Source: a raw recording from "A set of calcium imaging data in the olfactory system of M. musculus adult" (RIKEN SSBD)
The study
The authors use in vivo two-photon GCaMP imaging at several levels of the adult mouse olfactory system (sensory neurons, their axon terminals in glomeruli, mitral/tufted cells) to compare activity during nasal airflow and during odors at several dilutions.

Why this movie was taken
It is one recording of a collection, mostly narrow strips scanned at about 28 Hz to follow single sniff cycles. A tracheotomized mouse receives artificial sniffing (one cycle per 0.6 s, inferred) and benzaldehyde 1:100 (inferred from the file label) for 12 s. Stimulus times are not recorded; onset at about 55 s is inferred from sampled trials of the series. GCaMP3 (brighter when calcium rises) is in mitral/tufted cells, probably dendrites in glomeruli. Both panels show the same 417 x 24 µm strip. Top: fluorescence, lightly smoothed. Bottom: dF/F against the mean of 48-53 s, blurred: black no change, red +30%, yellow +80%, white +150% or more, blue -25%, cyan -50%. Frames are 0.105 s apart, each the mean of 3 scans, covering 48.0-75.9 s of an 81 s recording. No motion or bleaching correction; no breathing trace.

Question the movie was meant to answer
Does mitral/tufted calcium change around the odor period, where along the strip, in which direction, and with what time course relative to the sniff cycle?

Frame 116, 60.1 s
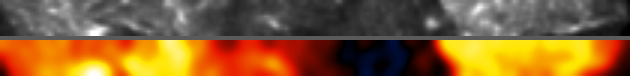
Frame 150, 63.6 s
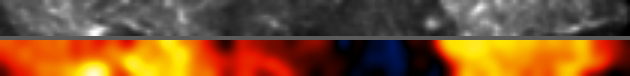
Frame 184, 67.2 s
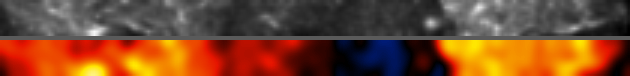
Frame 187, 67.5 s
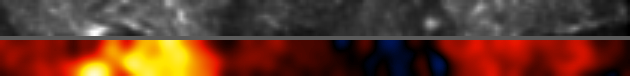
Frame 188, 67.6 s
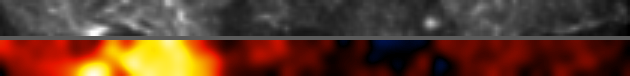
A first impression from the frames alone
Neighbouring dendritic groups respond to one odor in nearly opposite sniff phases. Seen: during odor the late-recruited dendrites crest about 0.3 s after the far glomerulus in a 0.6 s cycle, so they peak in its troughs (for example 66.3 versus 67.1 s). The relation holds for about 10 s. Additive out-of-focus signal from the excited glomeruli would create in-phase, not opposite, modulation. Inference: candidates are feedforward inhibition on each volley, a long-latency receptor input, drive from the exhalation phase, or a tuft population dominated by mitral cells, which in other work tend to fire later in the sniff than tufted cells. The phase itself could be a circuit-level odor code.

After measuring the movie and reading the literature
One glomerulus fires in its neighbours' gaps
While a mouse smells benzaldehyde, one slowly recruited patch of its smell centre brightens between its neighbours' sniff-by-sniff flashes and jumps brighter still when the odor stops, in all four repeats of one recording site.

What causes the opposition is untested: no receptor imaging, changed sniff rate or drug exists here. What is seen is firm for one field. In this strip of mouse olfactory bulb, benzaldehyde drives a far glomerulus and a dense patch at once, each rippling with the sniff. Beside the dense patch an area about 75 um wide lights up over two to three seconds. I infer it is a glomerulus. It ripples in the opposite phase in 63 of 64 cycles over four trials, cresting 0.29 s after the far glomerulus in a 0.60 s cycle.

Neither motion nor averaging explains this. Lateral displacement is under a tenth of an enlarged pixel, stray light would be in phase, a static bright spot carries 1-3% ripple, and averaging three scans blurs all regions alike. Axial motion cannot be excluded.

Two facts narrow the cause. Opposite phase belongs to the odor period: in air beforehand the phase is shared, and afterwards it returns to about 0.1 s of that, in 4 of 4 trials, with a noisy last estimate in the main movie. And when odor ends, the patch jumps by 0.57-0.70 of baseline while the far glomerulus collapses, in 4 of 4.

A slow drive minus the far trace, fitted only to the ripple, predicts a jump of 0.48-0.58. A delayed positive copy fits the ripple equally well but predicts a fall, so only the offset separates them. I therefore favour sustained excitation with inhibition following each sniff, at about 45%.

Several results count against the simple form. In the first two seconds the far ripple is full, yet the patch barely ripples (ratio 0.11-0.21, later 0.35-0.73). Larger far cycles do not reliably bring larger dips (r 0.15-0.43). The nearer dense patch predicts less than the observed jump. The middle strip also rises at offset, by 0.02-0.19 (all). Direct suppression of this glomerulus's receptor neurons would look the same (about 25%), and late excitation with a separate offset response remains possible (about 22%). A mitral-tufted explanation has no direct support.

The source paper was not available; a paper on phase coding of odor identity, cited in PMC7378796, is probably it, so phase differences between glomeruli are likely its topic. The nearest paper opened, PMC6597857, reports inhalation-linked suppression and diverse latencies in the same cells. What may remain new is the combination in one net-excited glomerulus: opposite phase only with odor, and an offset jump near the size its ripple predicts. One field, one odor and one sniff rate limit generality.

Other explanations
1. Direct odor suppression of the receptor neurons feeding this glomerulus (inhibitory odor, antagonism or block), relieved between sniffs and after odor. About 25%. For: gives opposite phase and offset jump. Against, weakly: the patch is net excited and builds over 2-3 s with no strong first-sniff response. Untested.
2. Excitation about 0.3 s late (slow receptors, or drive at exhalation) plus a separate offset response. About 22%. For: fits the ripple equally well. Against: alone it predicts the wrong sign at offset, 4 of 4.
3. Mitral versus tufted difference. About 5%. Cell types not separated. PMC7378796 reports different sniff phases, but in air the phase is shared here.
4. Artefact. About 3%. Lateral motion is too small; stray light would be in phase; averaging 3 scans (0.105 s per frame, 5.7 frames per cycle) blurs both regions equally and cannot create a relative half-cycle lag; gamma and smoothing do not reverse phase; excerpting 48-75.9 s only shortens the after-odor record. dF/F normalisation was redone from the gray panel. Negative electronic coupling is not favoured: the bead jump is -0.02 to -0.05 and the middle strip follows far weakly (gain -0.03 to -0.08, R2 0.08-0.17). But the middle strip also rises at offset, by 0.19, 0.02, 0.17, 0.15, so a weak shared offset effect exists. Axial motion is not excluded.

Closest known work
Nearest opened: PMC6597857 (passages). Same: two-photon GCaMP in mitral/tufted cells, artificial inhalation, diverse odor latencies and inhalation-linked suppression, said to be more common at 2 Hz in Economo et al. 2016. Different: 0.25 Hz, suppression scored below baseline. Left as possibly new: a net-excited glomerulus with half-cycle opposite ripple, shared phase in air, and an offset jump of the size its ripple predicts.
PMC8578712 (passages): suppressed glomeruli turn to a slow tonic rise under glutamate-receptor block; no opposite phase in passages read.
PMC8059884 (passages): slow facilitating glutamate input and slow return after odor; onset latencies spread about 0.1-0.2 s.
PMC7378796 (passages): mitral and tufted cells prefer different sniff phases; single-cell type difference.
PMC11908152 (passages): suppression grows with excitation; amplitude, not phase.
PMC3610170 (passages): sniff timing shapes glomerular output; this contrast not found.
Iwata 2017: not available, not opened.

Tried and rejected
- Lateral motion: too small.
- Additive out-of-focus light: would be in phase.
- Fixed antiphase of the patch: rejected, shared phase before odor, 4 of 4.
- Delayed excitation alone: fits the ripple, wrong sign at offset, 4 of 4.
- Dense patch or middle streak as subtracted source: jump underpredicted (0.22-0.34 and -0.01 to 0.21).
- One constant subtractive gain over the whole odor period: fails in the first 2 s.
- Aliasing: folding about 15 cycles samples the full cycle.
- Diaz-Quesada 2018 and Fukunaga 2014 not in the open collection; my id for Economo 2016 was wrong.

